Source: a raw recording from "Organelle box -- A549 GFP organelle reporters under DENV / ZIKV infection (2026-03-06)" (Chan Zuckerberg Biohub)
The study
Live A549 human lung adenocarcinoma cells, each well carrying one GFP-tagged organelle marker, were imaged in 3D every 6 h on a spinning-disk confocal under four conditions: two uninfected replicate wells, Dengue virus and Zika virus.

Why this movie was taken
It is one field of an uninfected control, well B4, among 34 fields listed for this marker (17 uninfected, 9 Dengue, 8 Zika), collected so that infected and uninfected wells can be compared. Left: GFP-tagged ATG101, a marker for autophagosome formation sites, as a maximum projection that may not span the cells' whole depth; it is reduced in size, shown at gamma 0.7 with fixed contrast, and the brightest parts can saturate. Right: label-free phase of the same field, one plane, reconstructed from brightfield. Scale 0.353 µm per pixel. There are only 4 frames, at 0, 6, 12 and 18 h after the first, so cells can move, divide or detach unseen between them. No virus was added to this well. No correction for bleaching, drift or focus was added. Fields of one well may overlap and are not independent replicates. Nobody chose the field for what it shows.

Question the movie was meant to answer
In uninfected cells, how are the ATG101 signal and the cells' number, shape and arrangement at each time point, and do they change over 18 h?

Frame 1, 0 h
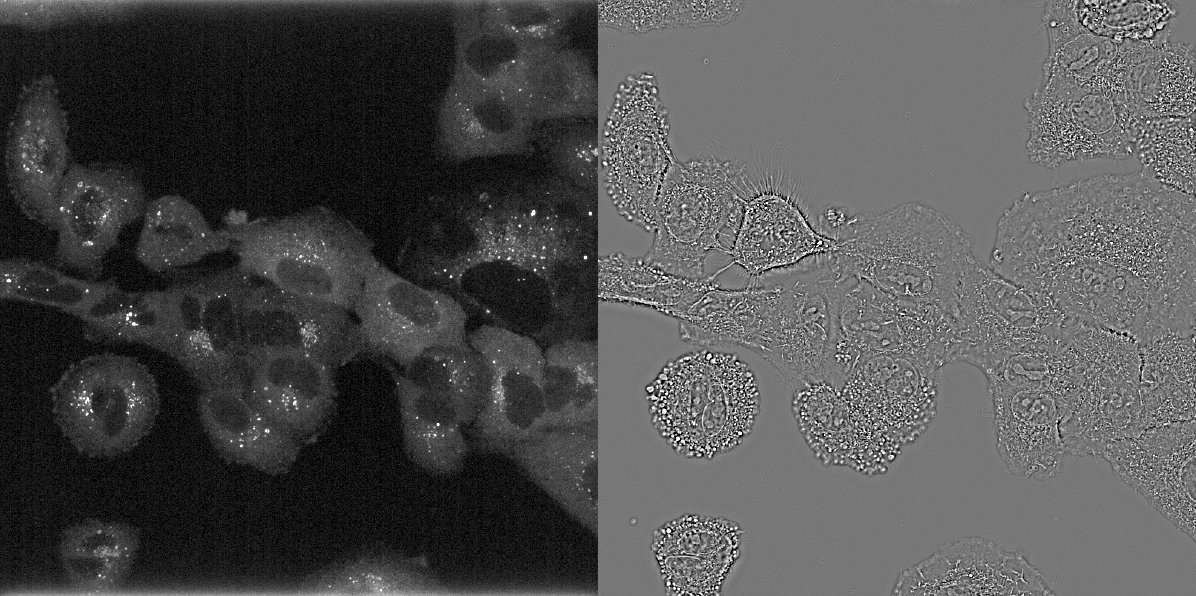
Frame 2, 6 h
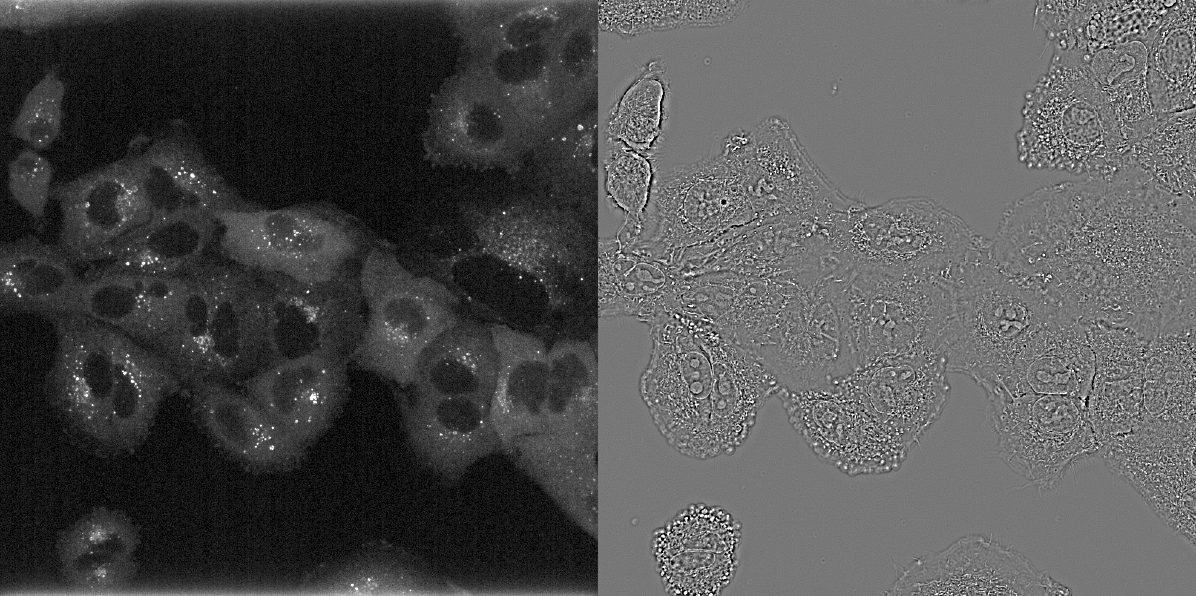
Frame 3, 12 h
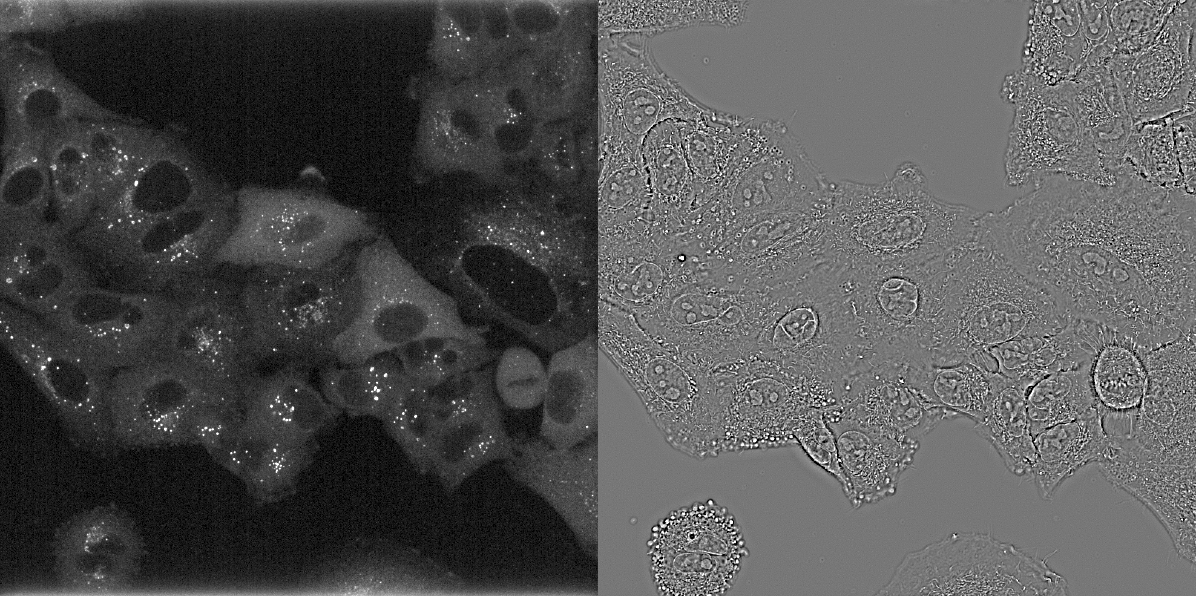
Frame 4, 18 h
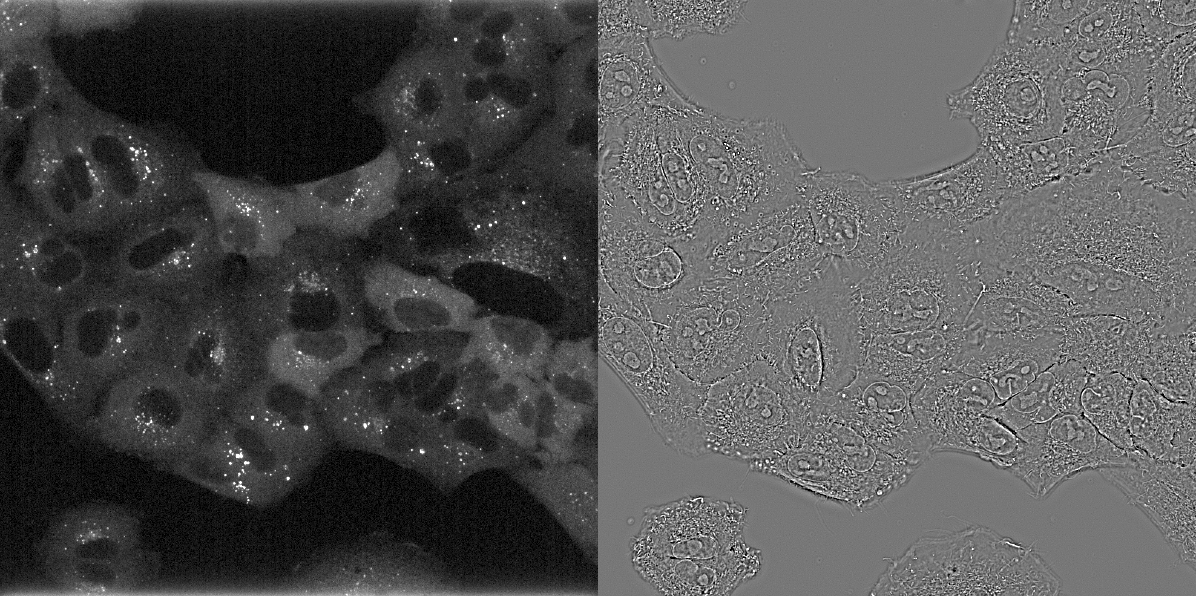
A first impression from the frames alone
Neighbouring cells compact and crease their nuclei in the same interval, and one seems to recover without dividing. At 6 h both cells have broad dark nuclei beside their clusters. At 12 h both show a compact, sharply outlined, creased profile in phase, and the ATG101 cluster now overlaps it. At 18 h one cell again has a broad, round dark nucleus with its cluster alongside, while the other keeps a narrow profile with slit-like dark lobes. No daughters are obvious at either place. Recovery in one cell without division weakens the early-mitosis reading and suggests reversible nuclear rounding or folding. Pressure from the growing sheet, or from a dense organelle cluster indenting the nucleus, could cause it. An aborted prophase or an engulfed cell (entosis) would be rarer alternatives. At 0 h the clusters sit toward opposite outer sides of the two nuclei, so the cells could be sisters sharing a state, but this is a guess. Identity across the 6 h gaps is probable, not certain.

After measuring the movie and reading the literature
Two neighbouring nuclei shrink and crease; one re-flattens
In uninfected lung cancer cells, two neighbouring nuclei looked smaller in outline and strongly creased at one time point, and six hours later one of the two looked broad and flat again with no sign of division, which fits the known, reversible wrinkling of nuclei but could still be cell overlap.

First, what could not be tested: nuclear height, lamin and DNA are absent, and cells were not followed between 6 h frames. So rounding and reversal are inferred, from one pair of cells.

What is seen. Two adjacent dim, spread cells each carry a tight ATG101 cluster. At 12 h 2 of 2 have a compact, rimmed outline with curved lines inside. A ridge filter scores these lines 27 and 30, against 11-18 in 17 of 17 other nuclei in the 12 and 18 h frames. The right cell scores 15, 15, 27, 15; the left 19, 14, 30, 28. So 1 of 2 recovers. The right outline goes 241, 243, 157, 222 µm2 and its GFP-dark area 190, 208, 57, 207.

What counts against a simple reading. Outline and dark area disagree at 12 h, so cytoplasm lies above, below or within the outline. The GFP maximum projection could produce the dark-area loss by itself, without any change in nuclear size; it cannot produce the phase lines, but a one-plane phase image could sharpen a nucleus that merely changed height. Raw rim amplitude rises modestly, and smoother surroundings inflate the ratio. One ordinary nucleus is also poorly dark. The longest line in the right cell is within control range.

What the first reader missed. The left nucleus was already two-lobed around its cluster at 0 and 6 h, and weak lines preceded 12 h in both.

Reading. Nucleolus-like bodies persist, neither cell rounds up, no extra dim daughter is evident, and a metaphase cell in the same frame looks quite different. Interphase folding with recovery in one cell is favoured (about 0.6). Overlap or a height change is the main rival (about 0.23); a spindle outline in uninfected2_0 looks like stacked cells. The cause is untested; the two nuclei move apart, 24 to 41 µm, against mutual squeezing.

Repetition. By eye, similar profiles appear in 2 of 5 other movies, both uninfected, but weaker (ridge 18-22), one within control range; paired timing with recovery in 0 of 5. Nothing follows about infection or about A549 cells in general.

Literature. The record has no paper. The nearest work opened, PMC13650492, shows wrinkles forming and vanishing in untreated low-density epithelial cultures with lower projected area and greater height. Wrinkled-tall and smooth-flat nuclei are known in endothelium (PMC12910434), and late-G2 indentations in PMC10338514. What remains new is a probable A549 example beside an ATG101 cluster. The archived z-stacks at 12 and 18 h would separate folding from overlap.

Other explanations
1. Overlap with another cell or lamella, or nuclei at another height relative to the phase plane (about 0.23). For: GFP inside the left outline nearly equals cytoplasm (0.97); a spindle outline in uninfected2_0 lies over a separate dark nucleus and looks like stacked cells. Against: no second nucleus or GFP level at 12 h; cluster stays at the outline. Decisive test, the z-stack, not available.
2. Late G2 or early prophase, aborted or continuing (about 0.1). For: indentations rise in late G2 and early prophase (PMC10338514). Against: nucleolus-like bodies, no round-up, no extra dim daughter nearby at 18 h by eye. Not excluded: an unseen division with one daughter displaced; the 18 h nucleus at 91% of its 6 h area cannot exclude it.
3. Organelle or centrosome cluster indenting the nucleus (about 0.2 as a contributor, not exclusive). For: the left nucleus surrounds its cluster at all times. Against: in the right cell the cluster is adjacent at 6 and 18 h without creases. No perturbation test.
4. Entosis (under 0.03): no inner cell body or vacuole seen.
5. Frame-wide focus or display artefact (about 0.03): 17 of 17 control nuclei are not creased.

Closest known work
Nearest, PMC13650492 (opened). Same: in untreated low-density epithelial cultures nuclear wrinkles form and vanish; wrinkling goes with lower projected area and greater height; reversal on re-spreading. Differs: MCF10A and RPE1 with live lamin B1; wrinkles came as neighbours approached, whereas this pair moved apart. Left as new: only a probable A549 example seen in phase, with an ATG101 cluster beside the fold.
PMC12910434 (opened): endothelial nuclei range from smooth and flat to wrinkled and tall; different cells, flow.
PMC10338514 (opened): inward indentations in late G2 and prophase, transient then irreversible; supports the mitotic rival.
PMC10308086 (abstract opening only): excess lamina area and nuclear shape.
PMC7262599 (abstract opening only): centrosomes under the flat nucleus in prophase.

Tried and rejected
Frame-wide drift, focus or repeated frames. Mitosis at 12 h, with the field's metaphase cell as positive example. Mutual compression (distances increase). 'Any sharp nucleus behaves so': a round sharp nucleus in DENV_5 keeps a dark interior (0.41-0.43) and an outside cluster. First rim script failed on array size, redone. Automated cluster distance judged unreliable. Hand ellipses mixed channels, so a same-channel GFP threshold and a ridge filter were added.

